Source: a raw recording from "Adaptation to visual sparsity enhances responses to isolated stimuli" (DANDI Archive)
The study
The authors image genetically targeted neurons of the motion-vision pathways in the optic lobe of living, head-fixed flies by two-photon microscopy while the fly views light and dark patterns. They ask whether and how these neurons adapt to stimulus sparsity, that is, whether contrast changes are rare and isolated or dense.

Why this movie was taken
It is one of many recordings across ON-pathway (brightening) and OFF-pathway (darkening) cell types, and was not chosen for what it shows. Tm2 neurons, OFF-pathway medulla cells, express GCaMP6f (brighter = more calcium) in a female 2-7 days old (w+; R28D05AD, UAS-GC6f; R82F12DBD). Neighbouring optic-lobe columns serve neighbouring points of the visual field. Top: fluorescence, background subtracted. Bottom: difference from each pixel's clip median (grey none, white brighter, black dimmer). One plane, 930 nm excitation; one minute starting 5.8 min into a 15 min recording; 13 frames/s, 4 averaged per frame (about 0.31 s), 195 frames. Scale, stimuli and stimulus times are not recorded. Speckle is photon noise; paired black and white edges may be tissue motion and faint stripes stray stimulus light. The view may be rotated or mirrored.

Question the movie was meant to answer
Does calcium in Tm2 neurons change during visual stimulation, and if so where, when and in which direction?

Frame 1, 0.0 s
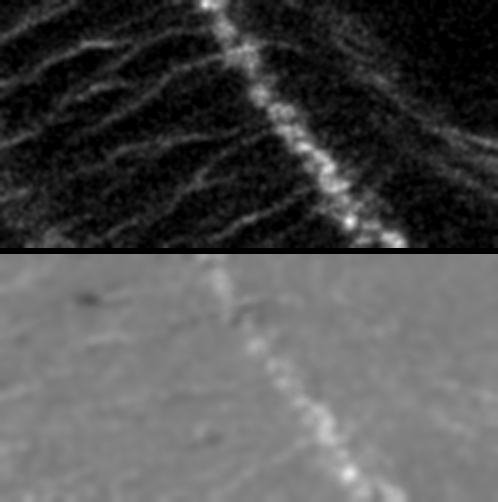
Tm2 neurons carry the darkening signal across the medulla, roughly one cell per column, so a row of them forms a map of neighbouring points in the fly's view. From other work, lamina L2 cells drive Tm2 strongly, and Tm2 passes the signal through cholinergic axons to T5, the OFF-motion detectors in the lobula. A local light decrement depolarises Tm2, opens calcium channels and should brighten GCaMP6f in its arbors, while brightening should lower it. The experiment asks whether this response depends on how sparse the contrast changes are.

Thin neurites converge obliquely onto a beaded band of densely packed arbors or terminals, probably one column's worth per cluster. This could be the deep medulla arbor layer (M9) or the axon endings in the lobula; one fibre seems to continue beyond the band, and faint fibres run past it, which slightly favours the medulla.

At this moment the band lies above its own median along most of its length, most strongly in a few clusters toward one end, while the thin neurites barely differ. Calcium is therefore probably somewhat raised across many columns, though one frame cannot show whether it is rising, falling or stimulus-driven. Paired edges along the fibres suggest slight tissue motion.

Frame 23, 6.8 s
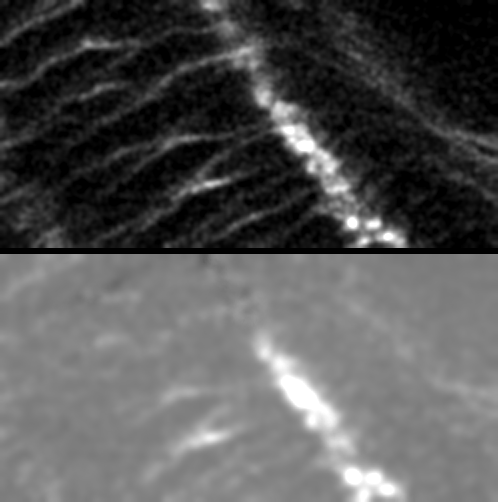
A contiguous group of Tm2 columns has just produced its strongest combined calcium rise so far, while their neighbours along the same band did not. The group had already risen well at 0.9 s and again at 2.5 to 2.8 s, to about three quarters of the present level, falling to or below median after each, and by 5.5 s it had dipped slightly below its median while the other end of the band sat slightly above its own. The new rise was staggered: the clusters at the edge of the group led and peaked at 6.2 s, while the middle of the group climbed on to its own peak now. Several thin neurites on the input side brightened too, so calcium rose in the fibres as well as in the arbors. Focus drift is an unlikely cause, because the far end of the band stays near its median.

The sharp spatial limit suggests retinotopic drive: probably one region of the visual field darkened, L2 and other inputs depolarised these Tm2 cells, and voltage-gated calcium channels opened. The lead of the edge clusters suggests that neighbouring points darkened at slightly different times. The earlier dip could reflect local brightening or decay after a previous response; without stimulus times neither can be confirmed.

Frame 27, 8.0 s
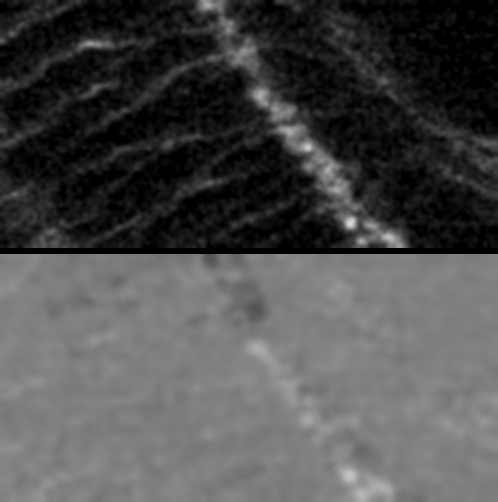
The active Tm2 columns fired a second calcium rise before returning almost to rest. Calcium in the group fell sharply within one frame of the 6.8 s peak, rose again at 7.4 s, then declined through 7.7 s to near its median by 8.0 s. The second rise was spread more evenly: clusters at the edge of the group regained strength while the former central hotspot stayed weaker, and one neurite serving other columns brightened briefly as the earlier brightest one faded. Individual columns therefore seem to receive separately timed input, probably from successive local darkenings, which fits a changing pattern better than one lasting dark stimulus.

The quick fall suggests that depolarisation ended, calcium channels closed, and pumps and buffers cleared calcium about as fast as GCaMP6f can report. Columns at the far end, slightly raised at 7.4 s, now sit slightly below their median, possibly from local brightening. Paired bright and dark edges along the band suggest a small tissue shift, so this dip and the residual glow remain uncertain.

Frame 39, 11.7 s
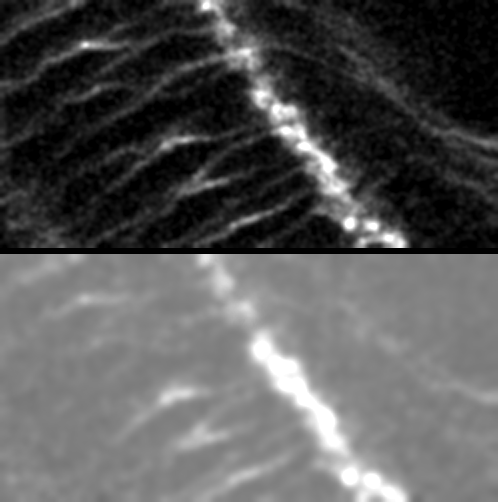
The Tm2 columns have gone through several separate rises and a shared low to their strongest and broadest calcium response so far. Calcium rose along the whole band at 8.6 s, most in the edge clusters. From 9.2 to 10.2 s the formerly active region stayed high, strongest near 9.5 s, while the far end mostly sat below its median; by 10.5 s nearly the whole band was at or slightly below median. At 11.1 s calcium rose again from the far end through the edge clusters, and by 11.4 s it had fallen back to about median from mid-band onward while the far end held on. Within the next 0.3 s calcium climbed steeply across a long unbroken run of columns, with a weaker rise at the far end. Two full responses 0.6 s apart show that these cells recover and can be driven again quickly.

Several input-side neurites brightened with their arbors, suggesting depolarisation along whole cells, probably by a broader darkening or several nearby ones. The preceding low may reflect brightening, or simply recovery. At 11.1 s one fibre brightened on both sides of the band, at a far-end arbor that rose with it, so calcium rose along an axon continuing past the band, strengthening the medulla (M9) reading.

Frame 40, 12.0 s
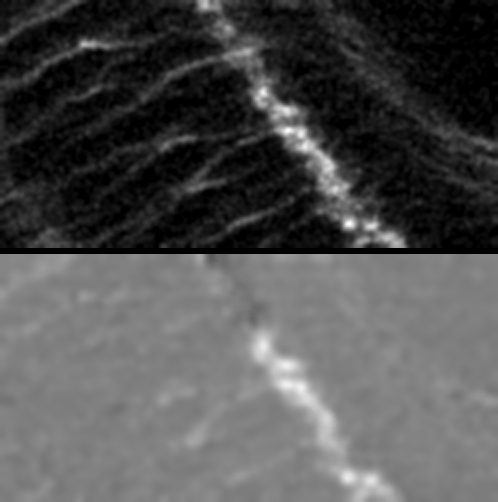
The Tm2 columns are already coming down from their broad calcium rise, and the map is splitting again into an active group and a quiet far end. Within about 0.3 s the long run of active columns lost much of its signal but stayed clearly above median, while the far-end columns gave up their weaker rise and now lie near or slightly below theirs, with a sharp border between the two.

Most input-side neurites faded too. One, joining the middle of the active group, stays slightly raised while its close neighbour has dropped, so individual cells may be recovering at different times, though a small tissue shift could mimic this.

The quick fall suggests a brief depolarisation, probably by a transient darkening, with the remaining glow reflecting calcium and GCaMP6f still clearing, or continued drive to these columns. The far-end dip could mean local brightening there, but it is small and patchy.

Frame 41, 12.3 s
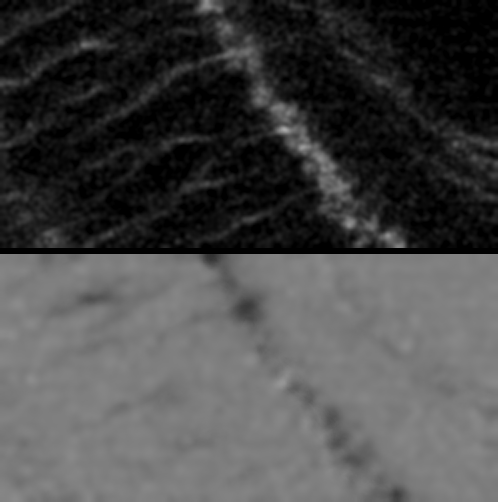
The Tm2 columns have shut off their calcium rise across the map, and many now sit below their usual level. Within about 0.3 s the whole active group fell from well above median to near or slightly below it, leaving only a small spot in mid-band marginally raised. A fall this complete argues against sustained drive: the depolarisation has probably ended, and pumps and buffers have cleared calcium about as fast as GCaMP6f can report.

The far-end columns have gone lower still, most clearly one cluster where an input neurite joins the band. That neurite and a few others also dimmed slightly, so the dip recorded as small and patchy at 12.0 s has deepened and now involves fibres as well as arbors. Because these cells are so often active, their median lies above rest, so a return to undriven calcium would by itself look like a dip. Local brightening that hyperpolarises Tm2 and closes calcium channels partly open at rest could add to it: in other flies Tm2 calcium falls when a bright bar crosses the receptive field (PMC8371135). A slight focus shift could also dim fibres and arbors together, and stimulus times are unknown.

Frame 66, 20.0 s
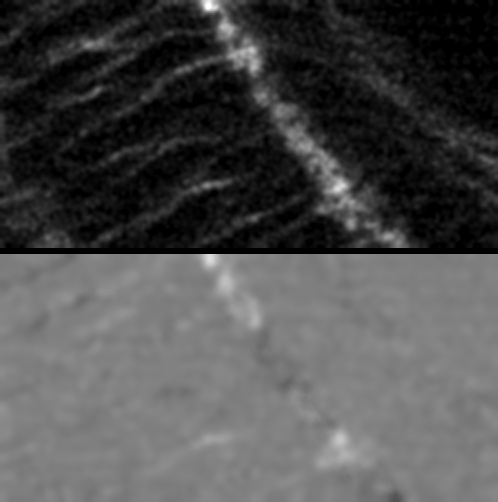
The Tm2 columns first fell silent together, and now the far end carries a clear calcium rise of its own. From 12.6 to 13.8 s calcium sat low and almost unchanging in every column, with frame-to-frame fluctuations four to five times smaller than usual; arbors and neurites were low together. Such a flat, shared low is what undriven Tm2 cells would show if the screen stopped changing, although no stimulus record confirms a pause. It gives a likely resting level for each column, well below the median.

Activity then returned weakly and in pieces. Most columns rose modestly at 14.8 s, the far-end column rose alone at 15.4 to 15.7 s, part of the formerly active group dipped at 16.0 s and the far end at 17.5 s, before another shared low at 18.8 s. Now the far-end columns are active together with a separate small cluster inside the formerly active group, while the columns between stay near or slightly below median. One input-side neurite, perhaps serving that cluster, is raised too. Two separated places in the visual field have probably darkened at about the same time, and a focus shift would not easily produce this pattern. The far end had joined the broad rise at 11.7 s; here it responds while most of its neighbours do not.

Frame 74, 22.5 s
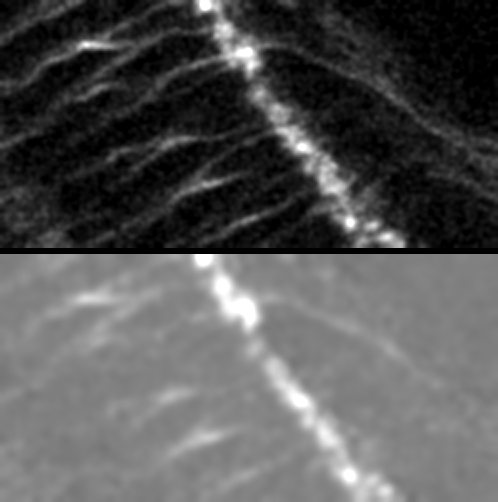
The Tm2 columns have gone from a map-wide low to a broad calcium rise led by the far end. The two-site activity recruited more of the formerly active group by 20.3 s, then faded almost to median by 20.9 s. Calcium fell below median along nearly the whole band at 21.2 and 21.5 s, though not quite to the flat low of 12.6 to 13.8 s, so withdrawal of drive is enough to explain it.

The far end then surged within about 0.3 s at 21.8 s, with a weaker rise beyond mid-band. It lost about half of that by 22.2 s, when the columns between the two sites were near or below median, and surged again now as those columns joined. A first local darkening was thus probably followed, within 0.7 s, by one that extended across most of the visible map. The far-end response is its strongest so far, while the rest of the band stays below its level at 11.7 s.

Several input-side neurites brightened, as did a long fibre leaving the far-end arbors on the output side, at both surges. Calcium thus probably rose in an axon heading for the lobula, further supporting the M9 reading.

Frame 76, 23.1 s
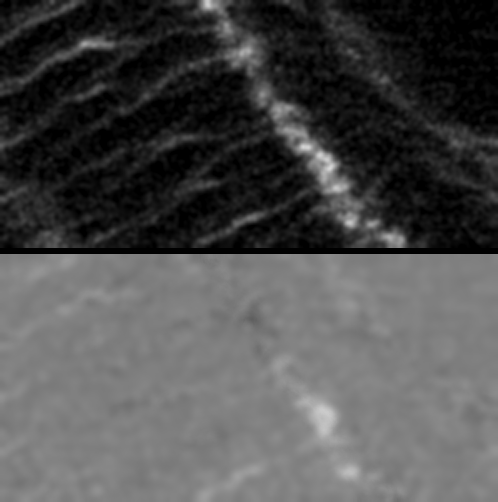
The Tm2 columns shut off their broad calcium rise in sequence across the map, far end first. Within about 0.3 s the far-end arbors lost 40 to 70% of their excess calcium and the output-side axon faded with them, while mid-band calcium went on rising to a peak at 22.8 s. By 23.1 s that group had fallen too, leaving a residue in one central cluster and a smaller one beyond it, while part of the far end sat slightly below median.

The far-end columns, first to surge at 21.8 s, were thus the first to fall, and the columns that joined late peaked later. This suggests brief local darkenings at different times, perhaps a shifting pattern, rather than one uniform dark flash. Focus drift would not easily raise some clusters while others fall.

One input-side neurite leading toward the still-active clusters stays raised, probably because those cells are still driven or still clearing calcium. Weak residual signal in fibres toward the far end could be slower clearance or a slight tissue shift.

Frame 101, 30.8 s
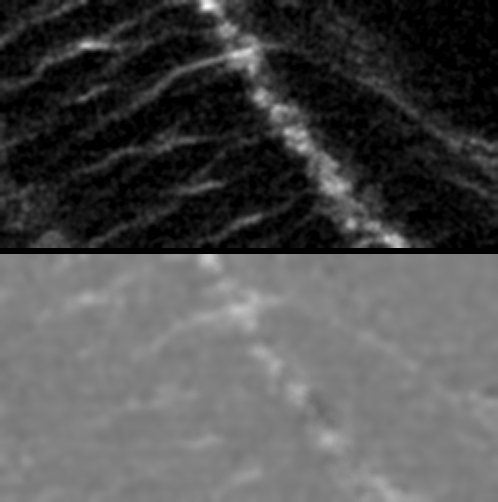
The Tm2 columns have passed strong, brief activity between the far end and mid-band several times, and a far-end response is now fading. At 24.0 and 24.3 s one far-end arbor rose strongly together with its input neurite and a fibre curving away on the output side. This is probably a single Tm2 cell active along its length, the clearest support yet for arbors in M9 with an axon leaving for the lobula. After a shared low at 24.9 s the far end surged again at 25.2 s, but by 25.5 s the strongest calcium lay in the formerly active group. By 27.1 s the far end was raised while neighbouring columns toward mid-band were below median, as expected if neighbouring points darken and brighten at different times.

At 28.3 s nearly every arbor was low, probably because drive was withdrawn or the scene brightened widely. Mid-band then rose strongly by itself at 28.9 and 29.2 s, and by 29.5 s most columns and many neurites had joined. That rise had faded by 30.2 s. At 30.5 s the same far-end cell was driven afresh, with arbor, input neurite and output fibre rising together while mid-band stayed near median. Now its arbor has lost over half of that signal, while the neurite keeps most of its own.

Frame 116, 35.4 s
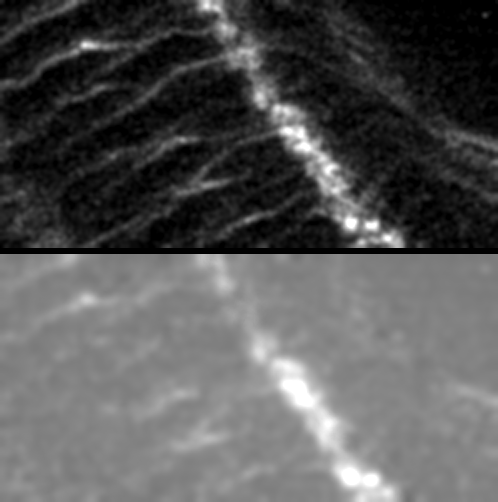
The Tm2 columns of the formerly active group have fired one of their strongest calcium rises so far, the last of several strong local responses that moved around the map. The rise at 31.4 s favoured this group. By 32.0 s the far-end columns had surged instead, with their input neurites and an output-side fibre, and by 32.3 s the remaining signal was spread along the band. From 32.6 to 33.2 s far-end calcium was below median while clusters at the opposite edge stayed raised, an opposition that defocus would not easily produce. At 33.5 s a strong rise ran from mid-band through those edge clusters while the far end stayed near median; by 33.8 s the edge had dropped out, leaving modest mid-band activity.

Within the last 0.3 s calcium surged again in a contiguous run from mid-band through the edge clusters, probably because that part of the visual field darkened. The far end is only modestly raised. Several input neurites and a distant output-side fibre also brightened, consistent with whole-cell depolarisation. These columns can still respond strongly after repeated activity, but without stimulus times adaptation cannot be judged.

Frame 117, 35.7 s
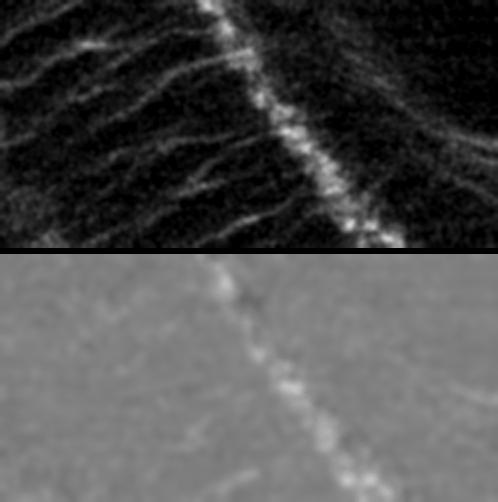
The Tm2 columns are ending their strong calcium rise almost as fast as it began. Within about 0.3 s the run from mid-band through the edge clusters lost most of its excess calcium, though it stays patchily above median. The former peak has shrunk to a small spot, and two edge clusters keep a modest rise. The drive has probably ended or weakened sharply, with the residue reflecting calcium and GCaMP6f still clearing, or weaker continuing input.

The fall is uneven: one far-end arbor that was only moderately raised has barely changed, which a uniform loss of focus would not easily produce. The dark patch beside it suggests a slight tissue shift, so its glow is uncertain.

Most raised input-side neurites have returned close to median, but one leading toward the edge clusters remains raised, as does the distant output-side fibre. Calcium may therefore be clearing at different rates in different cells or compartments, though a small shift could contribute.

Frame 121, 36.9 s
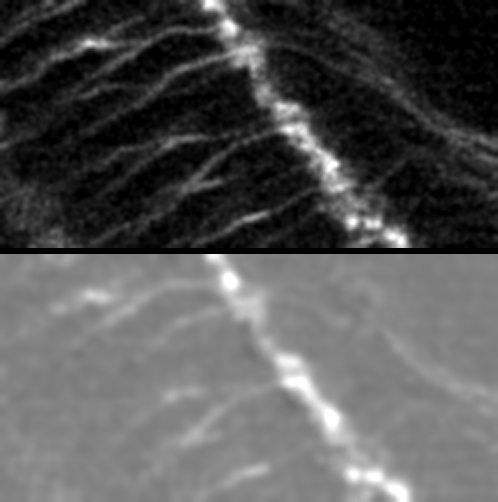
The Tm2 columns at the two ends of the map surged one after the other, then nearly the whole band joined in a strong calcium rise. At 36.0 s far-end arbors surged with an input neurite and the edge clusters also rose, while mid-band stayed only slightly raised. By 36.3 s the far end had lost most of its signal as columns from mid-band through the edge clusters rose strongly. Activity had shrunk to separate patches by 36.6 s, still strong in mid-band and at the edge, with a few columns between slightly below median, before the broad rise within 0.3 s. This sequence suggests local darkenings at different times, followed by a broader or multi-site one.

Many input-side neurites and several output-side fibres rose too, including the one curving from the far end, so whole cells probably depolarised. The tissue has shifted slightly, so movement may exaggerate the fibre signals, but would not easily produce the preceding sequence. The far end's two surges within about 1 s show that these columns can be re-driven quickly.

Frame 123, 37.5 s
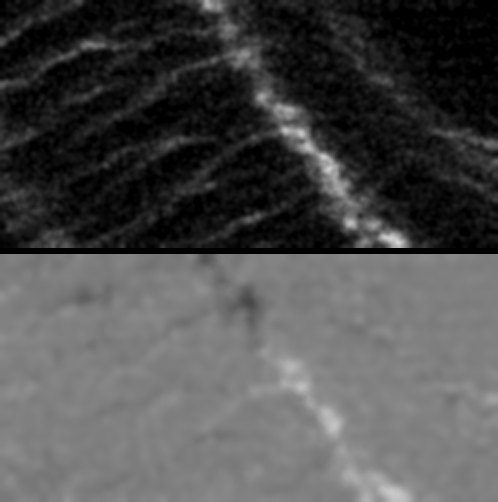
The Tm2 columns are shutting off their broad calcium rise unevenly, far end first. Within about 0.3 s the far-end arbors lost most of their excess calcium, while columns from mid-band through the edge clusters stayed strongly raised, one mid-band hotspot close to its peak. By 37.5 s the far end had fallen below median, most clearly where an input neurite joins the band, and the rest had weakened but remained above median.

This repeats the order seen at 22.5 to 23.1 s. The far-end dip stays above the flat low of 12.6 to 13.8 s, so an end to the drive is enough to explain it, and inhibition by local brightening need not be added, though it remains possible. The other columns were driven a little longer and are now clearing calcium. Defocus alone would not easily dim one end below median while the other stays raised.

The input neurite serving the mid-band columns stayed raised with its arbors at 37.2 s and has nearly faded now, as expected for whole-cell activity. The output-side fibres dimmed sooner, so part of their earlier signal may have been the suspected movement or focus change.

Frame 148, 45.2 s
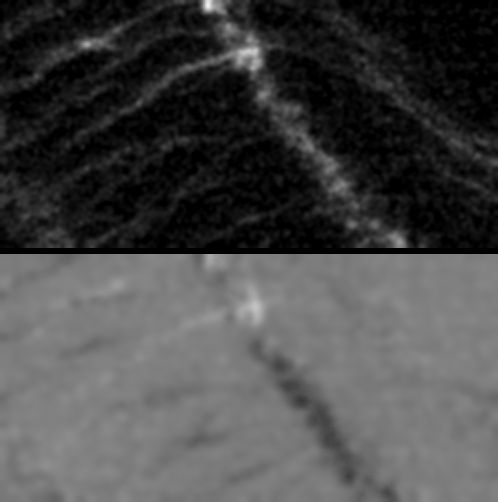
The Tm2 columns from mid-band through the edge clusters have dropped to a deep calcium low beside a far-end column that is still raised, after a series of strong rises at both sites. Nearly the whole band rose at 38.8 s, most in mid-band, which stayed high with the edge clusters until 39.7 s while the far end fell below median. By 40.0 s most columns were near or below median. The far end then surged from 40.3 to 40.9 s, and its cell was still raised at 41.2 s with its input neurite and, faintly, its output-side fibre. A modest rise spread over much of the map around 42.2 s, the far end rose alone at 43.7 s, and at 44.3 s a mid-band cluster surged together with the far end. Within the next 0.9 s the run from mid-band to the edge fell by several hundred units while the far-end column and its neurite stayed up.

The sharp border between neighbouring columns argues against defocus. Probably one part of the visual field darkened while drive to the adjoining part ended. The low reaches about the same level as the flat, shared low at 12.6 to 13.8 s and does not go below it, so undriven rest beneath an activity-lifted median explains it; inhibition by brightening is possible but not needed. Several of their neurites dimmed too, as expected for whole cells.

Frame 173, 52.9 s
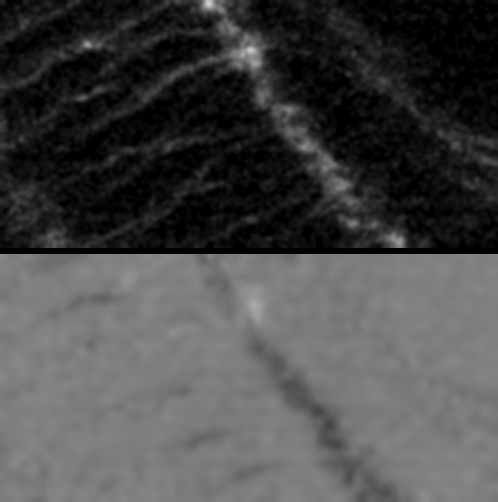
The Tm2 map first went flat and quiet for a second time, and since then has shown only brief, local rises. From 45.5 to 46.8 s every column sat low with almost no change between frames, as at 12.6 to 13.8 s, about 33 s earlier. The band's level in the two lows agrees within a few per cent, so bleaching or lasting defocus is not what keeps calcium low. A pause in the changing stimulus is a likely cause, though unrecorded.

Single sites then rose in turn: part of mid-band at 47.1 and 50.2 s, more clearly at 51.1 s while the far end and edge clusters were low, the far end at 51.4 s, mid-band again at 52.0 s, and the far-end column at 52.6 s, which is now fading. Mid-band input neurites rose with their arbors at 51.1 s. These exchanges would not easily come from defocus, and they suggest small darkenings at separate points in the visual field. The edge clusters stayed below median throughout.

Returning repeatedly toward the same low supports undriven baseline beneath a median lifted by earlier activity, rather than sustained hyperpolarisation by brightening. Weaker or rarer darkening than before, or adaptation, could account for the sparser responses; without the stimulus these cannot be separated.

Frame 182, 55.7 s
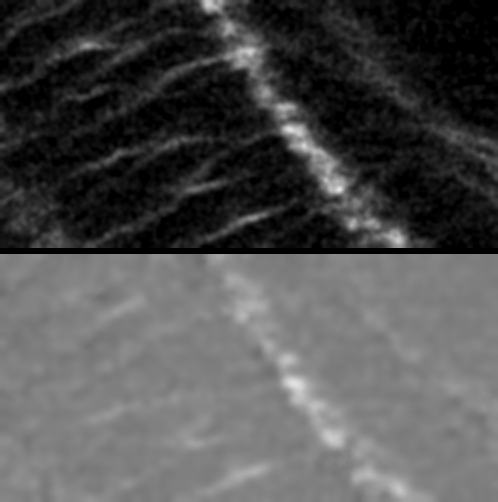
The Tm2 columns have left their low-calcium state with a nearly map-wide rise, the broadest since 45.2 s but only moderate in size: measured from the flat lows, mid-band reaches little more than half of its height at 11.7 s. The quiet spell was therefore not a complete loss of responsiveness, although reduced drive or partial adaptation remain possible. Activity first returned locally: at 53.5 s calcium rose mainly in mid-band. By 53.8 s mid-band had fallen while the far-end column and its input neurite were raised. At 54.8 s that pair was well below median with most of the map, yet the outermost edge cluster was raised, an opposition that defocus would not easily produce. Paired edges suggest movement in some of these frames.

After another shared low at 55.4 s, most columns rose within about 0.3 s, most strongly in mid-band. Probably a broad or multi-site darkening depolarised them together. Several input neurites and, weakly, an output-side fibre brightened too, consistent with whole-cell activity. The preceding low lies near the flat lows, so undriven baseline explains it without inhibition.

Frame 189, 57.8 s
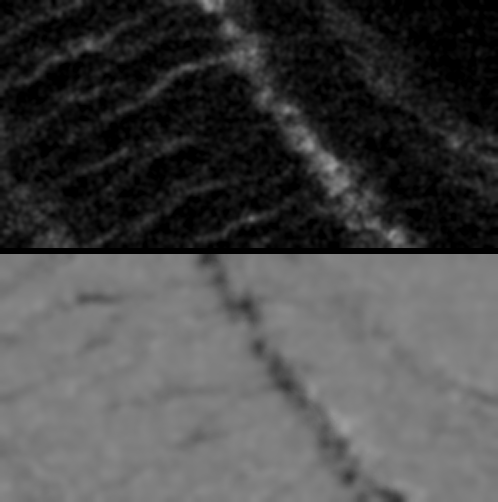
The Tm2 columns have shut down their broad calcium rise in the opposite order from 23.1 and 37.5 s: this time the far end outlasted the rest. Within about 0.3 s activity moved to the far-end arbors and input neurites as mid-band faded and some edge clusters dipped below median. The far-end column then did more than hold its calcium: it stayed well raised and reached its highest level at 56.9 s, over a second after the map-wide rise, before falling through 57.2 s to about median at 57.5 s. At 56.6 s a separate patch between mid-band and the edge rose for a single frame while columns between the two sites were low.

This reversed order, with a late peak, argues against a fixed difference in clearance speed and favours differently timed or repeated local darkenings. At 57.5 s the far-end cell's neurite and output-side fibre appear to outlast the arbor, but the tissue shifted noticeably in that frame, so slower clearance in the fibres cannot be inferred.

Nearly the whole band is now below median, and several neurites are slightly low, close to the level of the flat lows. Withdrawn drive is enough to explain this; widespread brightening or slight defocus could contribute.

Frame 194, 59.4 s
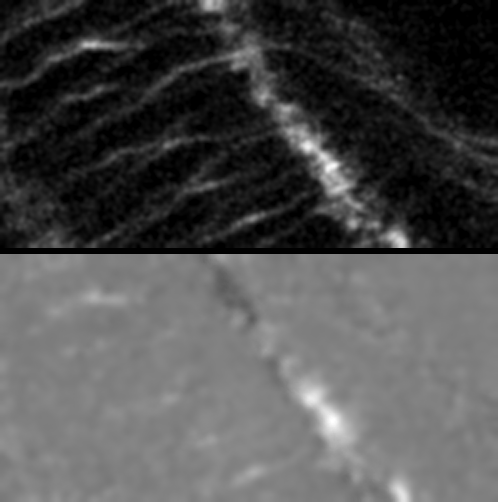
The Tm2 columns from mid-band toward the edge have switched from a shared low to a strong local calcium rise, while far-end arbors stay below median. First, at 58.2 and 58.5 s, only the outermost column beyond the usual far-end cell was clearly raised, joined by weak signal in nearby input neurites, as the mid-to-edge run stayed low. By 58.8 s that column had fallen, and most of the map was still low at 59.1 s. Within about 0.3 s two adjoining mid-band clusters then surged, along with a separate edge cluster; columns between them only approached median.

Probably two nearby points in the visual field darkened, depolarising these cells and opening calcium channels. Several neurites brightened, but one lies among fibres heading toward the quiet far end and fibres look sharper generally, so focus probably contributes there; it would not explain the opposed arbor signals.

Near the minute's end, Tm2 calcium still rises locally and quickly: measured from the flat lows, this mid-band peak reaches about three quarters of its maximum at 11.7 s. Such strong rises have been rare since 45 s, however. Stimulus locking and adaptation to sparsity remain untestable here.

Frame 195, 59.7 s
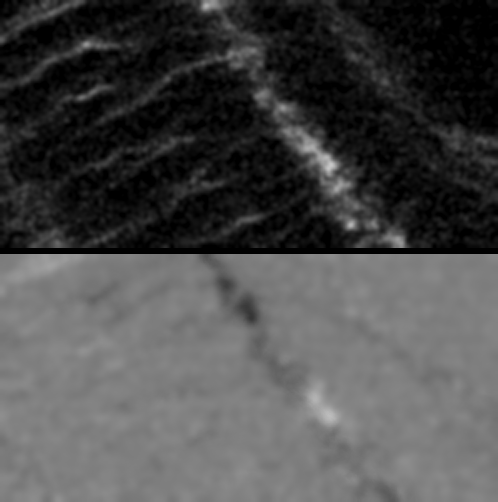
The Tm2 columns are ending their two-site calcium rise at different rates, edge first. Within about 0.3 s the edge cluster fell from strongly raised to slightly below median, while the two adjoining mid-band clusters lost much of their excess but remain the only clearly raised arbors. Drive to the edge cell has probably ended, whereas the mid-band cells are still clearing calcium or receiving weaker input. The edge cluster lies at the limit of the imaged area, so a small tissue shift may exaggerate its fall.

Far-end arbors sank further below median, most deeply in two neighbouring clusters, to about the level they held in the flat lows. Withdrawn drive is therefore enough to explain them, although inhibition by local brightening cannot be excluded. The input-side neurites raised at 59.4 s have faded, including the one heading toward the quiet far end, while another fibre bundle nearby brightened without a matching arbor rise. That mismatch suggests movement or focus affects the fibres, but would not easily explain the surviving mid-band activity.

